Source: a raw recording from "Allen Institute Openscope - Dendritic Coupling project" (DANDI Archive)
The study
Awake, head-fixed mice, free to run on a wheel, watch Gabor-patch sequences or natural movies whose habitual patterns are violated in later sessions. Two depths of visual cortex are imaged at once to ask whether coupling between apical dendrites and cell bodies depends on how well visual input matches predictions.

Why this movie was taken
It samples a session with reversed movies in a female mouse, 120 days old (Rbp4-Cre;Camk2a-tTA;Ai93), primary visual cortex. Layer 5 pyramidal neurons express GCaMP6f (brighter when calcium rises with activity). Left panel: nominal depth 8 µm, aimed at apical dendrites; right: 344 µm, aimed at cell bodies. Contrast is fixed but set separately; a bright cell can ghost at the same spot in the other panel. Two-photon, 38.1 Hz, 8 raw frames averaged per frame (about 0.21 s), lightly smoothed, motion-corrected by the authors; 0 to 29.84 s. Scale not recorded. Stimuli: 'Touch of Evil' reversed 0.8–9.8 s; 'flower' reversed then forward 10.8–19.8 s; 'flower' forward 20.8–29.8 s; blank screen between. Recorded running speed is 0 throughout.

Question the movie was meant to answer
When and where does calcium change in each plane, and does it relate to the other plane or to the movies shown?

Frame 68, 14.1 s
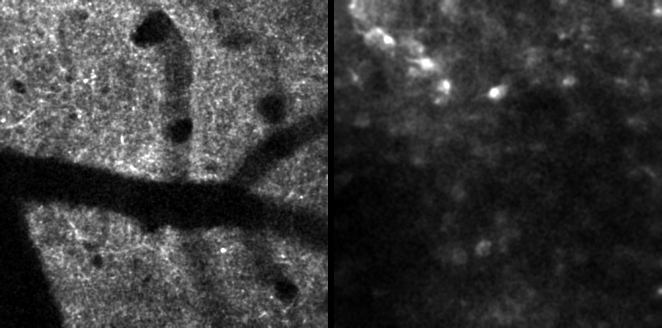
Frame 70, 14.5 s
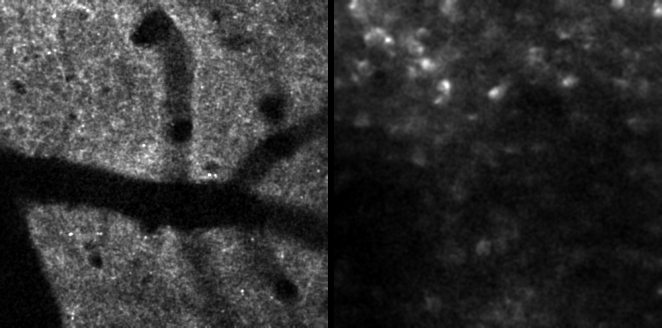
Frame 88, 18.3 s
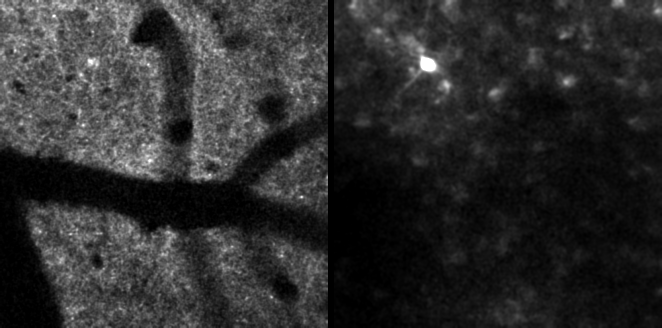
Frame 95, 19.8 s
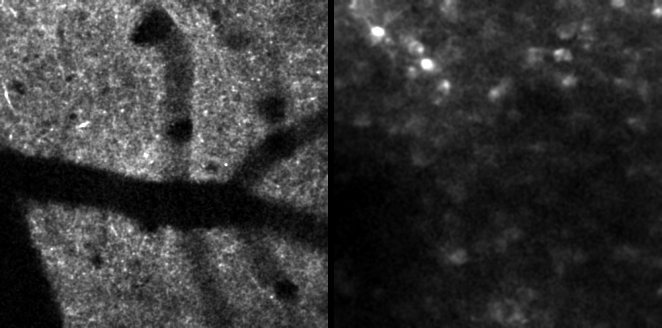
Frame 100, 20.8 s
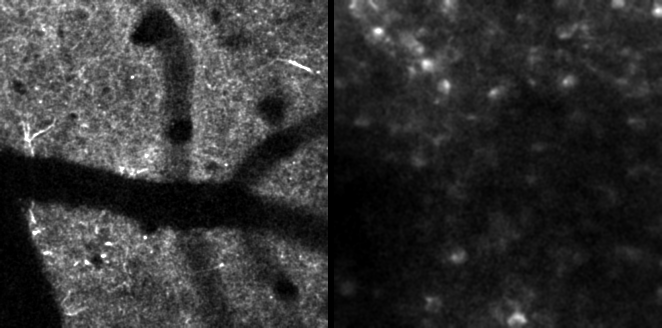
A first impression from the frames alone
The same two somata and a nearby edge tuft region brighten together twice, 13 s apart. At 14.1 s the corner-side soma of the chain and the pair's steadier member both flare while a curved branch near the adjoining edge of the tuft plane lights. At 27.5-27.9 s the same two somata are bright again, and a short tuft segment lights in what looks like the same edge region. The notes compared that segment only with the distant pair member and did not consider the corner-side soma, which lies much closer beneath it. Layer 5 apical trunks rise roughly vertically, so this is one of the better candidates here for a repeated soma-tuft pairing, or for a small recurring ensemble. Two repeats, with other cells active at 14.1 s, could still be coincidence.

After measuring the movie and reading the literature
Two cells flashed together twice, dendrites differed
Two nearby deep cell bodies brightened close together twice in 30 seconds, but a different dendrite stood out above them each time, and the two cells had no shared onset in two short recordings made earlier in the same mouse.

The claim is that two layer 5 cell bodies and a patch of apical tuft near the field's edge brightened together at 14.1 s and again about 13 s later, suggesting a cell caught with its own tuft, or a small recurring ensemble. The deciding tests, tracing the trunk and using the whole session, could not be run. The one that could, whether the same branch relit, went against the claim.

The cell bodies are real. The corner-side cell flares at frames 7, 68-72 and 134; the pair's steadier member at 68-69 and 132-135. They coincide at 2 of 3 corner events, with no lateral motion. At the second, the pair member leads by about 0.4 s. An abutting corner-side cell flares at 68 but not 134, so it matters which is meant.

The dendrite is where the claim fails. At 14.1 s the edge branch is a curve running to the field border; at 27.7-27.9 s it is a horizontal segment higher up. They share no pixels and their traces are uncorrelated (r = 0.00). The curve is silent at the second event. The segment is at best faint at the first: about 5% of random tissue patches match that frame as well, and it matches frame 76 better, when both cells are quiet. In identified V1 layer 5 cells, branches of one tuft correlate at 0.92 (PMC6974354), so these probably belong to different cells (inference).

The two cell bodies alone correlate (0.61), and this survives background subtraction and leaving out either event. That counts against pure coincidence, and against the large population event at 14.1 s being the whole cause. But the pair was picked after the fact, and repeated shared onsets exceed chance in all four movies opened, so shared drive is ordinary here. Its source is untested.

The same field was imaged in this mouse at 107 and 112 days. After alignment (deep-plane correlation 0.89 and 0.91), cells at the same positions share 0 onsets over 6 corner and 3 pair events. Tuft depth differed, so branches could not be compared.

Averaging to 0.21 s cannot create these flares, but can hide a lag, and a 30 s excerpt makes two events look like a rule. I conclude that two cells shared drive in this clip beneath unrelated dendrites (about 82%); a pairing specific to this session is not excluded. The record reports nothing like it. Recurring co-active cells in visual cortex are known (PMC8376248); nothing of substance is left as new.

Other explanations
Small ensemble or pair specific to this session (about 10%). For: r 0.56-0.61, robust to dropping either event. Against: 0 shared onsets in two earlier sessions, 0.4 s lag at the second event, corner cell fires without the pair member at f7. A stable pair is less likely than a session-specific one.
Repeated soma-tuft pairing, corner soma with edge tuft (about 4%). For: the f134 segment rises with the corner soma at f133-134, and three patches along its line reach z about 7 at f68 without local background subtraction; the pattern match at f68 is borderline (4.9% of boxes). Against: ring-subtracted segment z is only 2.3 at f68, the corner soma's strongest event; it matches f76 better, with the soma quiet; no tissue pixel exceeds z 4 at all three corner events; the curve is silent at f134.
Two branches of one cell lit one at a time (about 2%). Against: PMC6974354 reports within-cell tuft r = 0.92 and under 3% branch-specific events; here r = 0.00.
Stimulus locking (about 1%). 14.1 s is 3.3 s into 'flower' reversed-then-forward, 27.9 s is 7.1 s into 'flower' forward. If playback was still reversed, the first shows content near 5.7 s of the forward movie: no exact match (inference; flip time unknown).
Motion, crosstalk or processing artefact (about 1%). Shifts at most 0.15 px. Deep signal under the f134 segment is z 1.6 and 0.1 at f133-134, so it is not a ghost of a deep cell. At f68 the deep signal under both masks is z 4.1-5.8, so faint bleed-through there is not ruled out. PROCESSING: averaging 8 raw frames (0.21 s) and smoothing cannot create a branch or a soma flare, but can make staggered onsets look simultaneous at f68; two-plane projection through a depth hides any trunk; the 30 s excerpt can make a two-event coincidence look like a rule.

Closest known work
PMC8376248 (passages opened) is nearest to the part that survives: recurring co-active cells in mouse visual cortex, tested with circular-shift surrogates. Same: co-active somata and type of test. Differs: layer 2/3, long sessions, many repeats. Left as new: nothing of substance; two shared events in one layer 5 clip, absent in two others.
PMC6974354 (passages opened): mouse V1 layer 5, semi-simultaneous soma, trunk and tuft imaging. Same: region, layer, compartments. Differs: identified single neurons. It finds tuft branches of one cell at r = 0.92, under 3% branch-specific events, and about 40% of somatic events lost before the distal tuft. That argues the two branches here belong to different cells; the 40% loss also means a missing tuft response at one event is weak evidence against a soma-tuft link.
PMC10860604 and PMC10192216 (passages opened): earlier OpenScope dataset. Same: mouse visual cortex, apical dendrites and somata. Differs: not the same neurons in both compartments, Gabor and visual-flow stimuli.

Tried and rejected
Motion or focus shift as cause: registered shifts at most 0.15 px; z-motion not measured directly.
Same-branch hypothesis by mask overlap, ring-subtracted traces and template matching, with positive controls (T96 re-finds f95-98, T100 re-finds f99-102): not supported; the f134 segment at f68 is borderline (4.9% of 329 matched tissue boxes). A wider box gave z 3.4 at f68, above all but 0.6% of those boxes, but the boxes are not matched to its size, so no p value is claimed.
Tuft pixels lit at every corner event: none. Tuft pixels lit at both pair events: 82 px above z 4, shift null mean 26, 95th percentile 92, p 0.057.
Neuropil spread as the cause of the soma correlation: rejected, r 0.56 after ring subtraction.
The f68 population event as sole cause: rejected, r 0.42, p 0.008 without it.
Overlap of cells active at both events: 4 of 87 against 1.4 expected, hypergeometric p 0.025. This goes against pure coincidence, but that ROI set lacked the two somata of interest because of its minimum spacing.
In day 112 the ring-subtracted pair trace merges f46-86 into one event, so event counts quoted are from raw traces; shared onsets are 0 either way.
Tuft branches in other sessions: planes at different depth show different dendrites.

